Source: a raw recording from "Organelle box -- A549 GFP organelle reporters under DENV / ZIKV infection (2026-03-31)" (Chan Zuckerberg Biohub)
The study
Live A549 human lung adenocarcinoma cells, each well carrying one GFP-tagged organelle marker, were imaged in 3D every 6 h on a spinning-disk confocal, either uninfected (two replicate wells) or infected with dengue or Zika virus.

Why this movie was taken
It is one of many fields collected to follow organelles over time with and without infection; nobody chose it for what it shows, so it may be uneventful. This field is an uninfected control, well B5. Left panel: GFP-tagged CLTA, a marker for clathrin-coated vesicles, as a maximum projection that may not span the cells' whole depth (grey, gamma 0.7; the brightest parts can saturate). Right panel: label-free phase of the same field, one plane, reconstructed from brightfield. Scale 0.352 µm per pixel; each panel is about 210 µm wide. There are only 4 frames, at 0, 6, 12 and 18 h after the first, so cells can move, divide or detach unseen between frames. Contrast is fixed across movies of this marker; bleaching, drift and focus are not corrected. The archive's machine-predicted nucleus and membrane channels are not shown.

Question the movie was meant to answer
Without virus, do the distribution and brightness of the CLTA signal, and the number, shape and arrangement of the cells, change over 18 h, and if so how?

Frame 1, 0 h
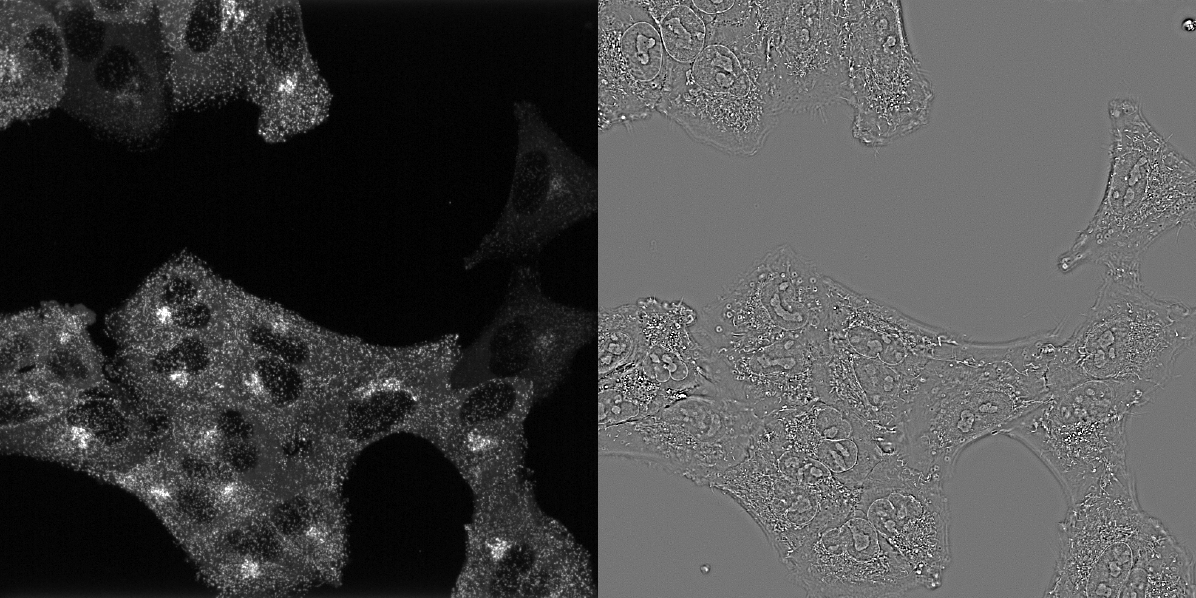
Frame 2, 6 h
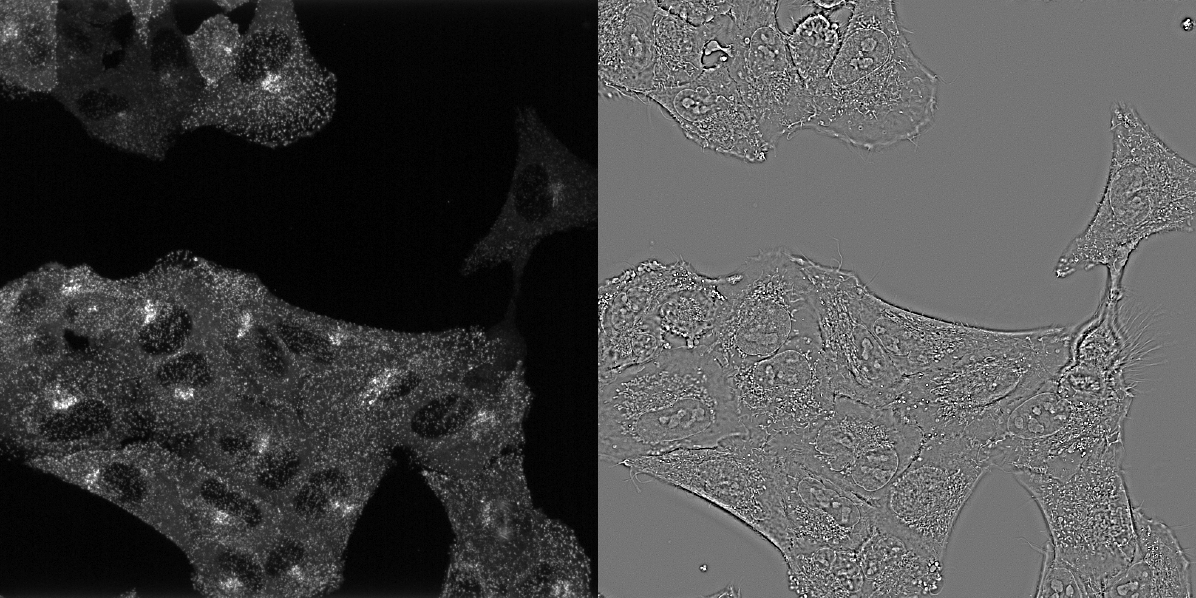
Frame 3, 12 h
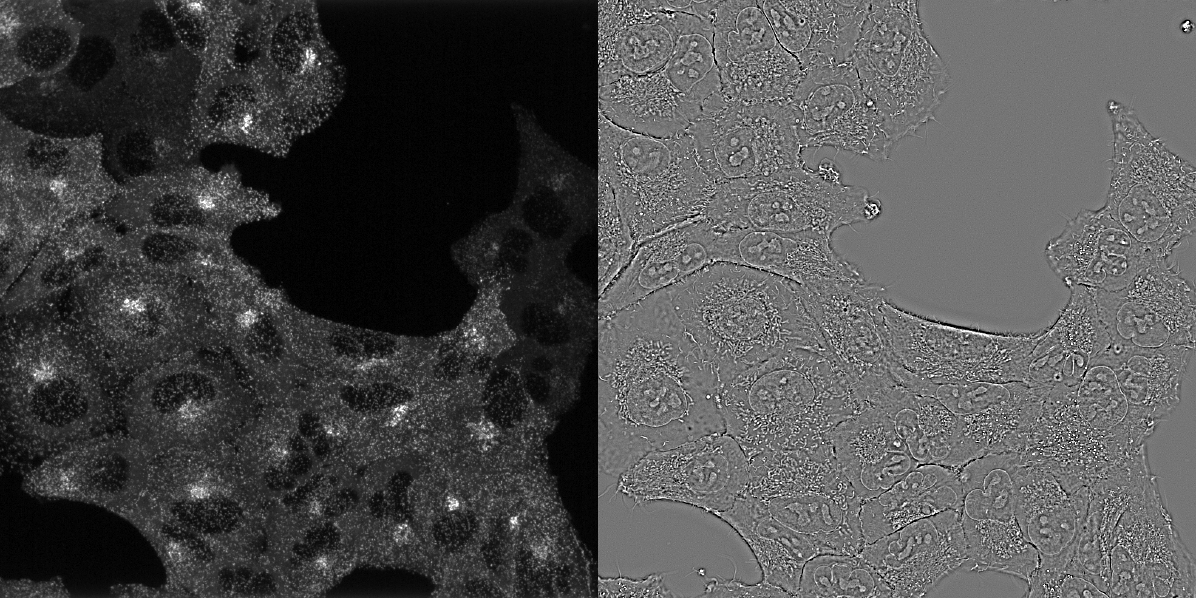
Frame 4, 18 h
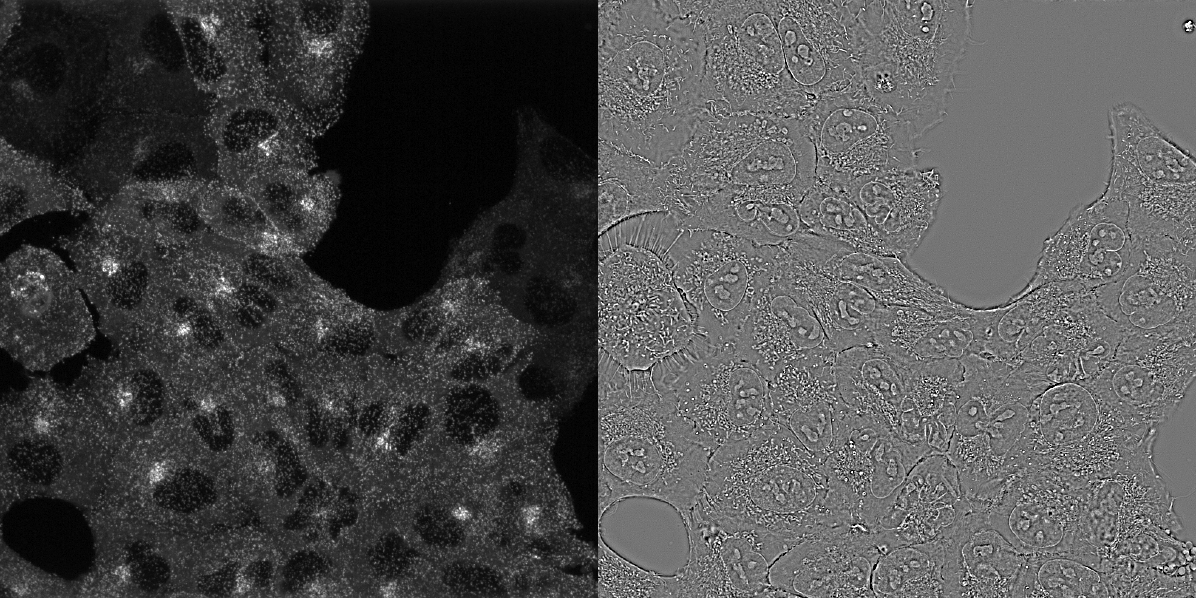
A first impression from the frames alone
CLTA forms a ring of coarse spots around a hazy patch, with no clear dark nucleus. At 18 h this cell has a rounded outline, with retraction fibres across the new cleft. It lacks the usual dark nucleus with one compact cluster beside it. Coarse bright CLTA spots form a ring beside a faint oval haze, while fine puncta persist over the rest of the cell. CLTA is known to move to the spindle in dividing human cells, so prometaphase with spindle clathrin and scattered Golgi coats is the leading guess. The cell is still broad and no chromosomes are clear. Swollen endosomes, a fragmented Golgi or stress contraction remain possible.

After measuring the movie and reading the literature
A dividing cell showing clathrin on its spindle
One uninfected lung cancer cell that pulled back from its neighbours at 18 h is most likely in early division, with the vesicle-coat protein clathrin on its spindle beside coarse clathrin spots, as already published for other human cells.

At 18 h one cell at the left margin of this uninfected sheet has pulled away from its neighbours, leaving retraction fibres. The first reader's description holds. Coarse CLTA spots form an open ring about 13 x 9 µm across, beside a faint oval about 10 µm wide, and the phase plane shows no nucleus.

The decisive tests, DNA, tubulin and a z-stack, could not be run. What could be measured separates this cell from interphase. The oval's puncta-suppressed brightness is 1.61 times its surroundings, and 1.36-1.80 when its centre is moved; the same ratio is 0.24-0.52 in 8 of 8 interphase nuclei. It does not by itself separate a spindle from Golgi blur: 16 bright clusters give 1.20-2.40. Two features I first leaned on are weaker than they looked. The dark core (core to shell 0.61) reaches 1.17 when the centre moves, and the spot fraction (5.1%) reaches 9.3%, overlapping the clusters' 7.1-31.3%.

Comparison cells help more. In 2 of 5 other movies, 3 cells show spindle-like CLTA haze: a fibrous spindle shape with coarse spots beside it and a star-like haze, both in Zika well D5, and a metaphase-like figure in uninfected well A5, with striated haze on both sides of a dark band. The latter is dimmer (1.11 and 1.38) and keeps a broad footprint, so a spread outline does not exclude division. The ring recurred in none of the three. Rods in phase were not significantly radial in our cell or in two comparison cells, so that test is uninformative.

Early mitosis is the best explanation, about 85%, most likely prometaphase (65%). The haze, missing nucleus and withdrawn edge are seen; the stage, the chromosomes in the core and the Golgi identity of the spots are inferred. A nucleus outside the phase plane, Golgi blur, stress and abnormal division remain less likely. The maximum projection could superpose spots from different heights and so draw the ring, and could lay Golgi over a nucleus; it would not readily turn a nucleus into a bright smooth oval, since all eight measured nuclei stay dark in projection. Gamma was undone and saturation covers nine pixels.

This is already known biology. The nearest paper opened, PMC2994903, shows CLTA at the Golgi in interphase and on the spindle in mitosis in human cells; PMC7875487 finds mitotic clathrin on the spindle, in cytoplasm and at coated pits in HeLa. Only the ring layout in one A549 cell is left, untested. In a screen of this kind, such cells could be mistaken for Golgi dispersal; how often was not measured.

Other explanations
1. Interphase cell with its nucleus outside the phase plane and Golgi projected over or beside it, about 7%. For: one phase plane; retraction fibres show it is low; a maximum projection can lay Golgi over a nucleus. Against: 8 of 8 interphase nuclei are dark even in projection, and no such dark area appears elsewhere in the visible part of this cell.
2. Out-of-focus Golgi blur, about 3%. For: 16 cluster positions have similar disc ratios (1.20-2.40), and spot fractions overlap once the centre is moved. Against: the haze lies to one side of the coarse spots. Clusters have core/shell of 1.97-4.76, but they were chosen by their bright peak, so this comparison is biased.
3. Swollen endosomes, stress contraction or early death, about 4%. For: withdrawn edge, some large spots. Against: no blebs or debris, fine puncta persist, and no reason for a smooth haze and no nucleus. No death dye exists.
4. Abnormal or slipped mitosis, which is a subtype within or just after mitosis, about 5% (about 1% if already back in interphase). For: several dark holes in the filtered image. Against: no nuclear fragments seen in phase. Not excluded.

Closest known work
Nearest: PMC2994903 (opened). GFP-CLTA in U2OS and endogenous CLTA in HEK293 are punctate with Golgi accumulation in interphase and on the spindle in mitosis. Its discussion cites GFP-clathrin reaching microtubules from early in mitosis. Same protein and change; different cell lines, fixed cells, no coarse ring described in the parts read.
PMC7875487 (opened): endogenously tagged CLTA in HeLa; mitotic clathrin is on the spindle, in cytoplasm and at coated pits.
PMC13400153 (opened): review; clathrin binds kinetochore microtubules.
PMC2518958 (opened): spindle-associated but not essential in DKO-R chicken cells; raises Golgi disassembly as an explanation.
PMC7614879 and PMC7521479 (abstracts only): retraction fibres in mitosis.
Left as new: only the ring layout of coarse spots in one A549 cell, which is untested.

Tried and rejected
Automatic haze search over 24 frames: returned bright patches, image edges and gaps rather than the visible spindles. Radial rods in phase: not significant in this or two comparison cells; rods could be mitochondria or chromosomes. First version of these measurements printed nothing. Automatic nucleus and cell-area finding unreliable; nuclei were then hand-picked and checked in phase. Haze ratio alone does not separate spindle from Golgi; smoothness and dark core, which I first relied on, weaken when the centre is moved.

